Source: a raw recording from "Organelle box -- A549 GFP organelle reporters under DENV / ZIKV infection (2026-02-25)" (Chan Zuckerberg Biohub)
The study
Live A549 human lung adenocarcinoma cells, each well carrying one GFP-tagged organelle marker, were imaged in 3D every 6 h on a spinning-disk confocal in two uninfected wells, one Dengue-infected well and one Zika-infected well. The collection follows organelles and cell form with and without virus.

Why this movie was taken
It is one of 17 uninfected control fields for this marker (this one in well A4), for comparison with the infected wells. It was not chosen for any event. Left: GFP-tagged ATP1B3, a plasma membrane marker, as the archive's maximum projection, which may not span the whole cell depth; it is shown at gamma 0.7 with fixed contrast, and the brightest parts can saturate. Right: label-free phase of the same field, one plane, reconstructed from brightfield. No nuclear or infection channel is shown. Scale 0.352 µm per pixel. Only 4 frames, at 0, 6, 12 and 18 h after the first, so cells can move, divide or detach unseen between frames. Bleaching, drift and focus are not corrected.

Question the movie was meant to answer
Without virus, what happens over 18 h to the ATP1B3-GFP signal and to the number, shape and arrangement of the cells, if anything?

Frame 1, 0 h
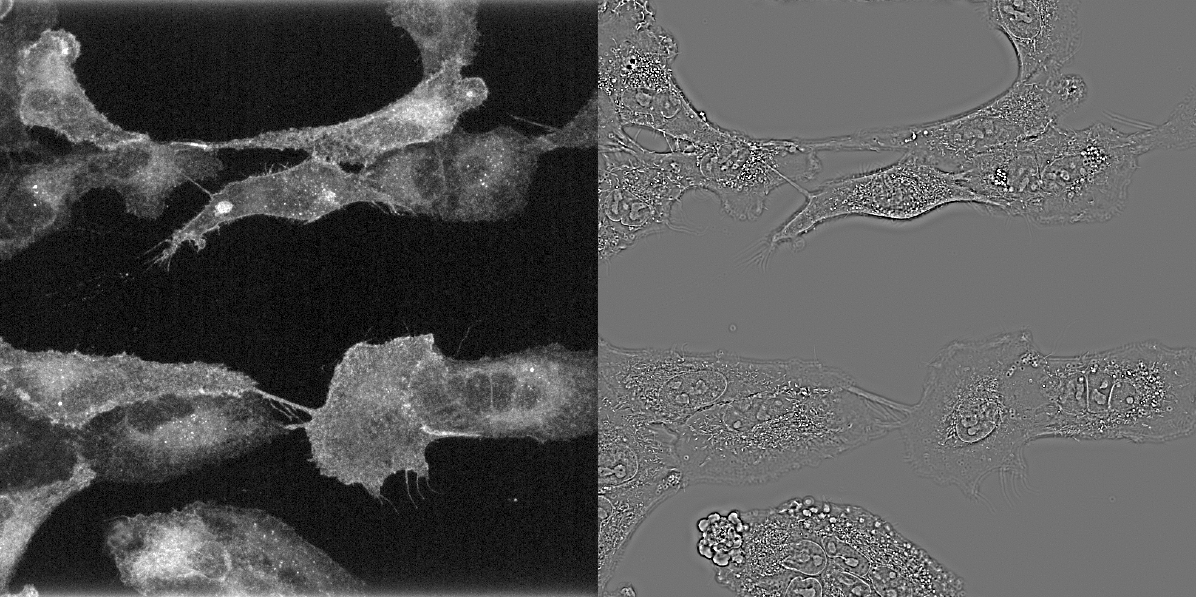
These A549 cells, a lung carcinoma line with alveolar epithelial features, carry GFP on ATP1B3, a β subunit of the Na⁺/K⁺-ATPase. From other work, the β subunit helps the catalytic α subunit fold, leave the ER and reach the cell surface, where the pump exports three Na⁺ and imports two K⁺ per ATP, sustaining ion gradients and cell volume [PMC8192048]. The marker therefore outlines the cell surface, while internal signal probably reflects protein being made, recycled or degraded. With no virus here, the series tests how far ordinary growth, migration and turnover alter signal and cell form over 18 h.

At the start the cells are attached, well spread and subconfluent, covering a little under half of the field in loose chains around open substrate. ATP1B3 covers the broad central cell and extends into its fine protrusions, which could be filopodia or retraction fibres; thin membrane processes also bridge it to neighbours. Beyond the tip of the upper spindle cell, a faint trail of ATP1B3 specks marks ground it or another cell has probably already left. Other cells show a dimmer surface with perinuclear haze and puncta, probably Golgi or endosomes, so marker level or distribution differs between cells. Phase shows intact nuclei with nucleoli in many cells. The broad cell's right-hand neighbour is multinucleate, with three nuclei pressed side by side in one outline. The large lower mass also contains several nuclei, but its ATP1B3 level changes abruptly across it, so it is probably more than one cell; the blebbed, weakly labelled cluster at its edge may be a dying cell or its remains. No cell is clearly in mitosis.

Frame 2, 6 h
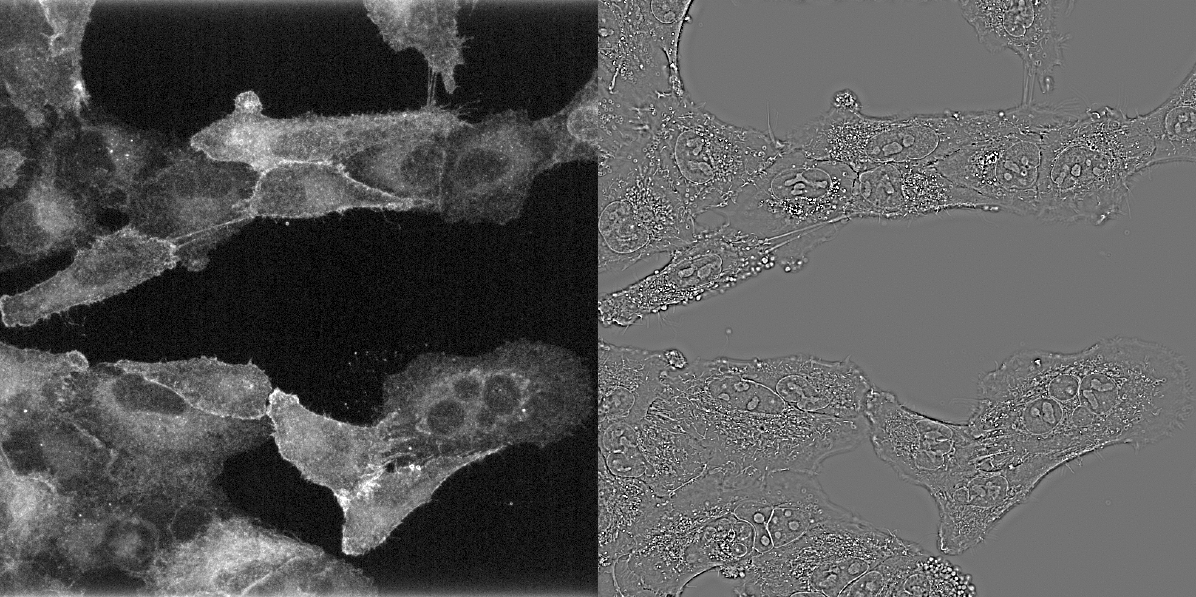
The cells are remodelling their contacts, and some have probably divided. Where the broad central cell lay, two smaller cells of similar ATP1B3 level now sit side by side, each with its own nucleus. The ATP1B3-rich border between them probably reflects two apposed, folded membranes rather than more pump, and finger-like processes reach from it onto the multinucleate neighbour. They are plausibly its daughters, though mitosis was not caught and a cell could have migrated in. The upper spindle cell may have divided too: two similar cells now lie apart, joined by thin strands that could be bridge remnants or retraction fibres.

The central group now abuts its left neighbour where thin processes bridged the gap. ATP1B3-positive specks lie on the substrate the broad cell's body vacated, far more densely than on ground that was bare before, so they are probably membrane it shed while retracting. The right-hand neighbour still holds three nuclei in one outline, now rearranged into a cluster with a small fourth body beside them, possibly a micronucleus; it has spread onto part of the broad cell's former ground, and its weaker ATP1B3 signal per area and thin margin suggest it has flattened. On the lower left, cells have filled much of the open substrate, and another cell there appears to hold at least two nuclei pressed together. ATP1B3 stays at the cell surface, still unequal between cells.

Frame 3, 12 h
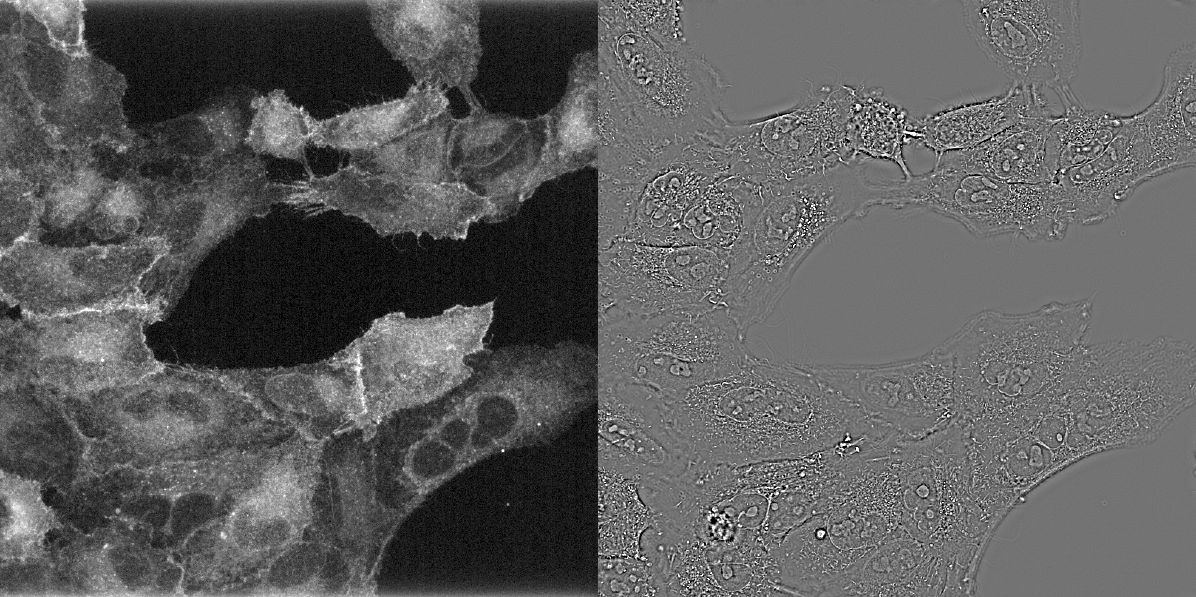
The cells are knitting into a more continuous sheet, which now covers about two thirds of the field; nuclei have become more numerous roughly in step, so division or immigration probably contributes alongside spreading and migration. The bay below the central pair has filled, and the left-hand spindle cell's neighbourhood has met the lower group along a new ATP1B3-rich seam. Around the remaining opening, several cells share smooth, inward-curved edges, which suggests tension, perhaps from peripheral actin bundles; actin is not labelled.

In the central group, a straight, bright border now stands where contacts were finger-like, consistent with flatter lateral membranes seen edge-on, although I cannot be sure it is the same pair. The upper chain has instead partly pulled apart. Where one long, ATP1B3-rich cell with a single visible nucleus lay at 6 h, two narrower cells of similar ATP1B3 level now sit end to end, joined by a short link that is bright in phase, with strands spanning new holes beside them. They could be daughters that have not yet re-spread, though no division was caught and the link could be a retraction fibre. The left one is compact and granular, its nucleus hidden; contraction or ill health remain possible, but it lacks the smooth, round outline of a typical cell in mitosis.

The multinucleate cell still holds three nuclei and the small fourth body, so it has survived 12 h without visibly dividing. ATP1B3 remains surface-associated and uneven, with no clear field-wide redistribution.

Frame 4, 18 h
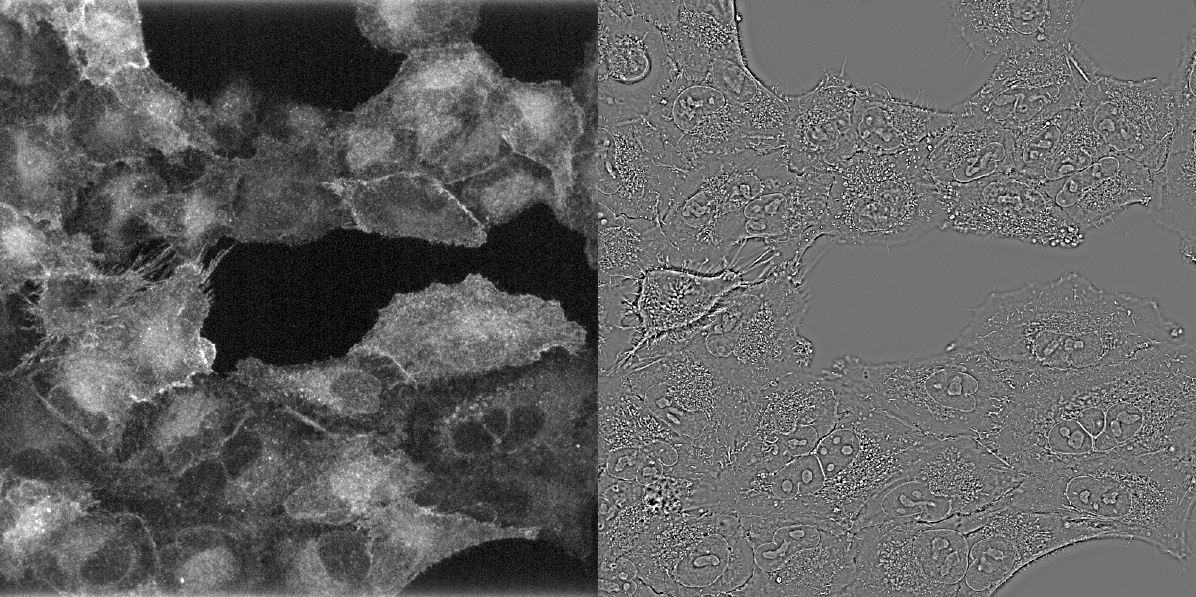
The sheet has become more continuous and now covers about four fifths of the field, and spreading has covered about three quarters of the open lower-right substrate while the visible part of the central opening has shrunk by about a third. The upper chain has closed its holes. Where its compact, granular cell stood, two spread cells with intact nuclei now lie side by side, but both carry much less ATP1B3 signal than it did, while cells of similarly high level lie further along the chain. The compact cell may therefore have moved along and re-spread, leaving neighbours to fill its place, or it may have thinned as it spread; its fate cannot be followed across the gap, and no division was caught.

Contacts remain dynamic. The central pair has lost its straight, ATP1B3-rich border as the right cell elongated away, leaving a short seam. On the left, one cell has contracted, drawing out parallel ATP1B3-positive strands, probably retraction fibres still anchored to neighbours or substrate. Beside it, a cell carries a bright, rounded edge protrusion, a bleb or ruffle where membrane probably overlaps.

The multinucleate cell keeps three nuclei, with clearer perinuclear puncta, possibly endosomes or Golgi; the small fourth body is no longer distinct. A second cell, toward the lower left, also holds two nuclei pressed together. Across 18 h without virus, visible nuclei roughly double and covered substrate rises almost as much, so the cells enlarge their sheet with little change in area per nucleus, while ATP1B3 stays largely surface-associated and uneven between cells.

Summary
A549 cells spread, migrate, increase in number and remodel contacts while keeping the Na⁺/K⁺-ATPase β3 subunit largely at their surface. Known work assigns β subunits a role in folding and delivering the pump that maintains Na⁺ and K⁺ gradients [PMC8192048]; pump activity was not measured here. At 0 h the cells formed loose chains around open substrate, with ATP1B3 marking their outlines and fine processes. By 6 h two smaller cells occupied the broad central cell's place, possibly its daughters, and cells had filled much of the lower left. By 12 h the groups had met along ATP1B3-rich seams, and smooth, inward-curved edges bordered the remaining opening, probably under tension. The upper chain had partly opened, and two narrower, ATP1B3-rich cells joined by a short link lay where one long cell had been, possibly its daughters. By 18 h that chain had closed again, the central pair had lost most of its bright border, and a contracting left-hand cell trailed ATP1B3-positive strands. The sheet grew by covering new ground, and its contacts kept rearranging.

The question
The movie answers this partly. Visible nuclei rise from about 20–23 to about 40 by eye, and covered substrate rises from about 46% to 82% of the field, so area per nucleus hardly changes and chains give way to a more continuous sheet without clear crowding. Parental A549 cells double in about 22 h [PMC1368995], so ordinary division could supply most of the increase; none was caught, and migration into the field could also raise the number. Individual cells change between spindle, compact and broadly spread forms within each 6 h gap. ATP1B3 stays surface-associated, with variable internal haze and puncta, in all four frames. Median signal over covered area ends about 14% lower, with most of the fall in the first 6 h, a small change that thinner cells, a changing mix of cells or bleaching could explain; there is no obvious loss or redistribution. Signal per cell remains unresolved because thickness, overlap and bleaching affect the projection. Two other uninfected fields also filled in, to about 81–85% coverage, but these few fields cannot define normal variation.

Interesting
1. A cell with three nuclei keeps them through 18 h, and a small fourth body, possibly a micronucleus, is visible beside them at 6 and 12 h. This persistence is fairly certain, despite the 6 h gaps. A second cell shows paired nuclei from 6 h to 18 h, probably the same cell. Failed cytokinesis or fusion could have produced such cells, and they may be arrested or cycling slowly. Imaging every 10 minutes with membrane and DNA markers, plus a cell-cycle reporter, would help separate these.

2. Bright ATP1B3 seams appear and disappear within 6 h, as in the central pair. I am confident of the change but not its cause: two overlapping membranes could explain it, as could β3 recruitment into contacts. Comparing β3 with a general membrane dye and E-cadherin in full z-stacks would test this.

3. ATP1B3-positive specks lay where the broad cell's body had retracted by 6 h, at least 20 times denser than on ground that had been bare, and a fainter trail already lay beyond the upper spindle cell at 0 h. They are probably shed membrane, with moderate confidence; migrasomes, vesicles formed on retraction fibres [PMC5674152], are a more speculative possibility. Fast imaging with a TSPAN4 marker, followed by electron microscopy, could distinguish them from other debris.

